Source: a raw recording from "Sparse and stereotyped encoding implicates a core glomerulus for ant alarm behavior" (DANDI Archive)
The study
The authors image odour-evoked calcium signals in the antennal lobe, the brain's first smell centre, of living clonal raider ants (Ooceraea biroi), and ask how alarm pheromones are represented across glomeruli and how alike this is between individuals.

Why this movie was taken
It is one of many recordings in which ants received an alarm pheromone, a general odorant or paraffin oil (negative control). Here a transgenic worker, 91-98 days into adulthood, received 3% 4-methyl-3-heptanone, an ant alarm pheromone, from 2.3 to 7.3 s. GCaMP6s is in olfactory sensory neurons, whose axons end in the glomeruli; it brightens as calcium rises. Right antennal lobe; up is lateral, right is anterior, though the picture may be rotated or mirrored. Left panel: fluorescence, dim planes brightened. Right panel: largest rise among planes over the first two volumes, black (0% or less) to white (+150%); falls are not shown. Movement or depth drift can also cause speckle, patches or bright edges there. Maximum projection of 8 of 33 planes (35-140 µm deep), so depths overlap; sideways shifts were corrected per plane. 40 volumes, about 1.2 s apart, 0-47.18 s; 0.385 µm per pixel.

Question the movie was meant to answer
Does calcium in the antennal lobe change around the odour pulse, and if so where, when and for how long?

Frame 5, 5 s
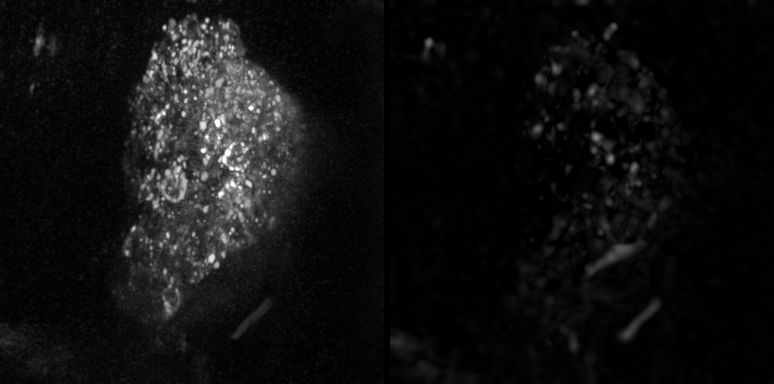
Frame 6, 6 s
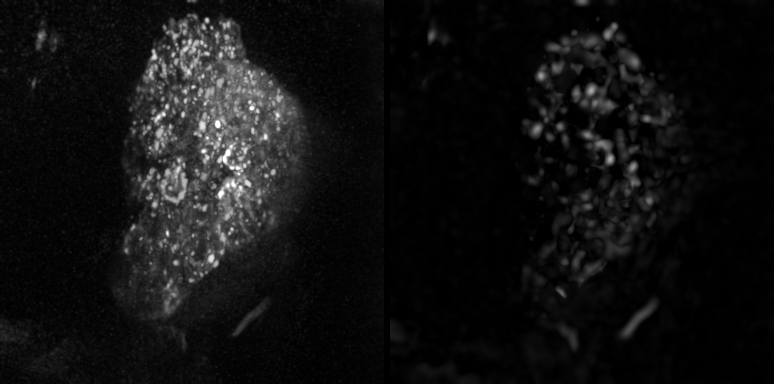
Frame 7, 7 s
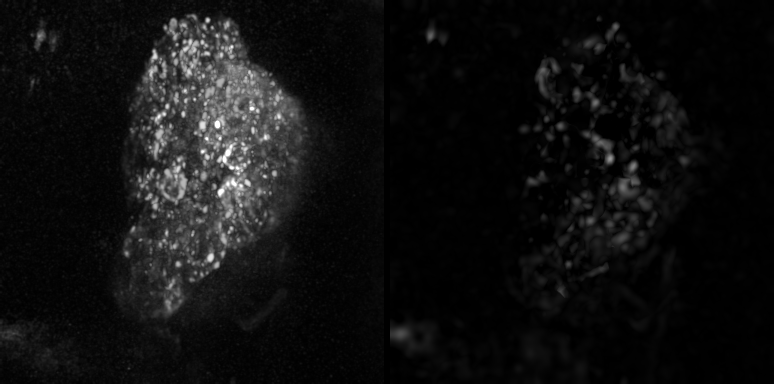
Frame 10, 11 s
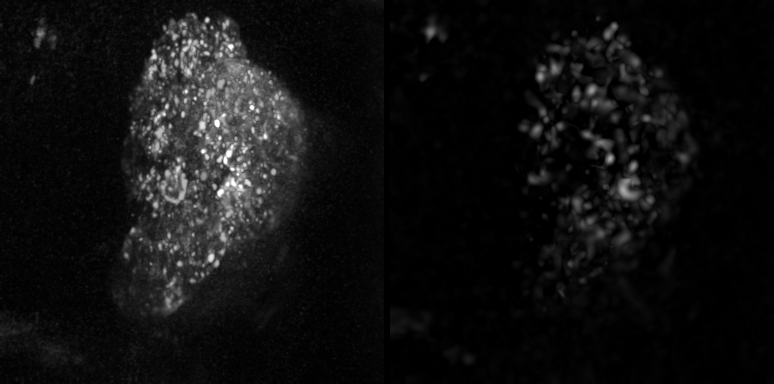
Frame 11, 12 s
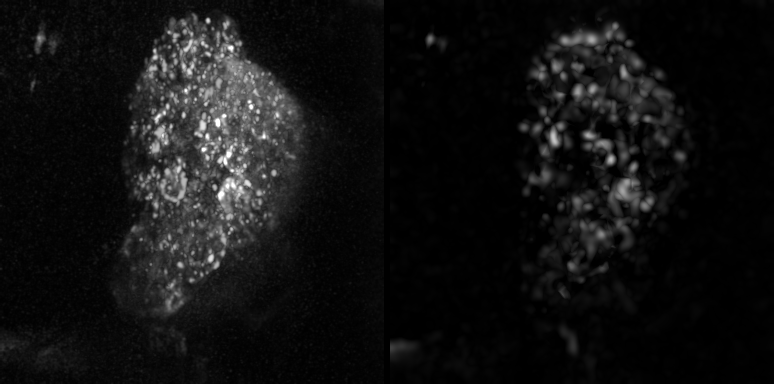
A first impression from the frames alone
One glomerulus-sized group of terminals brightens during the pheromone pulse and outlasts it by several seconds. These terminals rise by about 13% at 5 s, peak near 18% at 10 s, after the valve closes at 7.3 s, and fall to 6-7% by 15 s. The rise is present at 5 and 10 s, when the surrounding axon pattern is close to its pre-odour form, so a new optical slice explains it poorly. GCaMP6s decay alone should not put the peak 2-3 s after closure, so lingering odour, continued firing or slow calcium extrusion is needed. Isopropanol raised roughly the same region in this ant, so the input may be broadly tuned or partly mechanical rather than specific to the alarm pheromone.

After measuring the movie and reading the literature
Alarm-odour patch recurs in one ant; timing unreliable
A small patch of smell-nerve endings in an ant's brain brightens after an alarm odour and does so again at the same place in both other trials examined from that ant, but its late peak and its duration cannot be trusted in this drifting recording and could largely reflect delayed odour delivery.

What fails or is missing comes first. No paraffin-oil movie, single planes or second reporter were available, so the decisive control could not be run. The patch does not stand out in its own movie (79th percentile), its peak and decay shift with the measuring circle, and its match to patches in other ants is not above chance.

What is seen is narrower. A search for the quoted values landed on the lateral-posterior edge at (154,73). A rise in frames 5-10 survives 96 of 100 circle placements and is present in frames 5, 7 and 9, when the lobe looks most like baseline. In 2 of 2 further trials of this ant, one with the same odour and one with isopropanol, the brightening falls on the same registered place. The joint score of the two pheromone trials is at the 99.4th percentile. I therefore think a stimulus-linked rise is real in this ant (about 70%), but pheromone specificity is not shown. Drift regression gives mixed support: the main rise fails in one of four variants and the repeat weakens with five components.

'One group' is doubtful, since an antero-central ring also rises in the dF/F panel. Other ants have lateral patches by eye (3 of 3), but I do not claim that they are the same glomerulus.

The kinetics are weaker still. The peak lies between frames 7 and 18, and the 15 s value spans -8 to +25%. In the dF/F panel the patch stays up until frame 22 and falls with the whole lobe in one step, a focal jump. A maximum over planes that hides falls, against a two-volume baseline, would produce such a course from drift.

A peak shortly after nominal closure would nevertheless be ordinary. Signed onset is frame 5 in both pheromone trials of this ant, about 2.5 s after opening, and in 4 of 6 movies overall. The raw metadata put the trigger at 3 s; companion methods use a 3 s delay, baseline frames 1-5 and peak frames 9-14. An equal lag at closure is inference. Against it, onset varies with odour and movie, and the 12% movie stays bright to its end, which lag cannot explain but drift or true persistence could.

'Lingering odour' is thus one sufficient branch of the first reader's explanation; continued firing and slow extrusion are neither needed nor excluded. The source paper could not be opened. The nearest opened paper, PMC11265976, describes the glomeruli and their time courses; stimulus-outlasting calcium is reported in ant and fly lobes. Only the isopropanol overlap, in one trial, is left over. A photoionisation trace and depth-registered single planes across paraffin-oil repeats would settle it.

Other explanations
1. Depth drift alone produced the rise (about 25%; near-certain contributor to the later course). For: focus changes from frame 3, the site follows the rest of the lobe (r=0.86 main, 0.89 repeat), a lobe-wide step at frames 22-23, and loss of the effect in some 5-PC regressions. Against: same registered place in 2 of 2 further trials; rise at frames 5, 7 and 9, nearest baseline; r=-0.37 with the rest of the lobe for the by-eye lateral patch in rec_16003287.
2. Continued firing, slow receptor deactivation or slow calcium extrusion (about 20% as main cause of lateness). For: the ring in rec_16003287 is still about 65% dF/F near 23 s; rec_15991935 and isopropanol stay raised, though drift could do that. Against: the by-eye lateral patch in rec_16003287 is at 34% of peak by frames 14-16 and 4% at 36-40.
3. Air-flow or mechanical input (about 10%). For: isopropanol raises the same place. Against: companion methods check each ant for constant baseline on paraffin oil. Not testable here.
4. Broad tuning: compatible with the main explanation and supported by 1 of 1 isopropanol trial, in which tissue edges also move.

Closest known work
Nearest: PMC11265976 (opened; same group, line and odour). Same: a few glomeruli respond to 4-methyl-3-heptanone and six are recognised across ants; baseline frames 1-5, peak window frames 9-14; captions show per-glomerulus time courses with a 5 s bar; slower decline for 3-hexanone in PGb of old ants. Differs: 2-week and 2-month ants, focal plots at 48%; isopropanol activated focal glomeruli only in young ants, whereas here undiluted isopropanol raised the same place in one 91-98-day ant. Left as new: only that single isopropanol overlap, without glomerulus identity.
PMC2841603 (opened; Camponotus fellah): some responses peak several hundred ms after odour end and most return over several seconds. Differs: other species, projection neurons, 1 s pulses, ratiometric dye imaging.
PMC5960692 (opened; Drosophila): receptor axon responses classed on, off or prolonged, with odour pulses checked by photoionisation detector. Differs: fly, 10 s pulses, sharp verified offset.
PMC8691435 (abstract only): clean-air pulses activate honeybee glomeruli; relevant to rival 3.

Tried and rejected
Cross-ant stereotypy: dropped, because the alignment test was not above chance; the crude bounding-box alignment is itself weak, so this is no proof of absence. Single-movie ranking: 79th (main), 82nd (repeat), 65th (isopropanol) percentile. PC regression: depends on PC number and ROI, and may absorb true signal. Decay time: dropped. Registration within this ant has modest correlations (0.52 repeat, 0.27-0.42 isopropanol), but a ring-shaped landmark agrees by eye. In the repeat, the antero-central ring gains in dF/F but falls 30-40% in the left projection. In rec_16003353 the lateral patch is strong only in some frames (10-12, 18, 22, 24), with 19-26% at frames 6-9.

Could the processing have made it? Partly. The right panel takes the largest rise over 8 planes against a two-volume baseline and hides falls, so any focus change lifts it everywhere. The left panel is a brightened max projection in which one plane can replace another, so percentages are not true dF/F. Planes 15 um apart can miss a glomerulus as tissue moves. I undid the gamma but not the depth brightening, offset or clipping. Rise timing near frame 5 is less exposed than amplitude or decay.

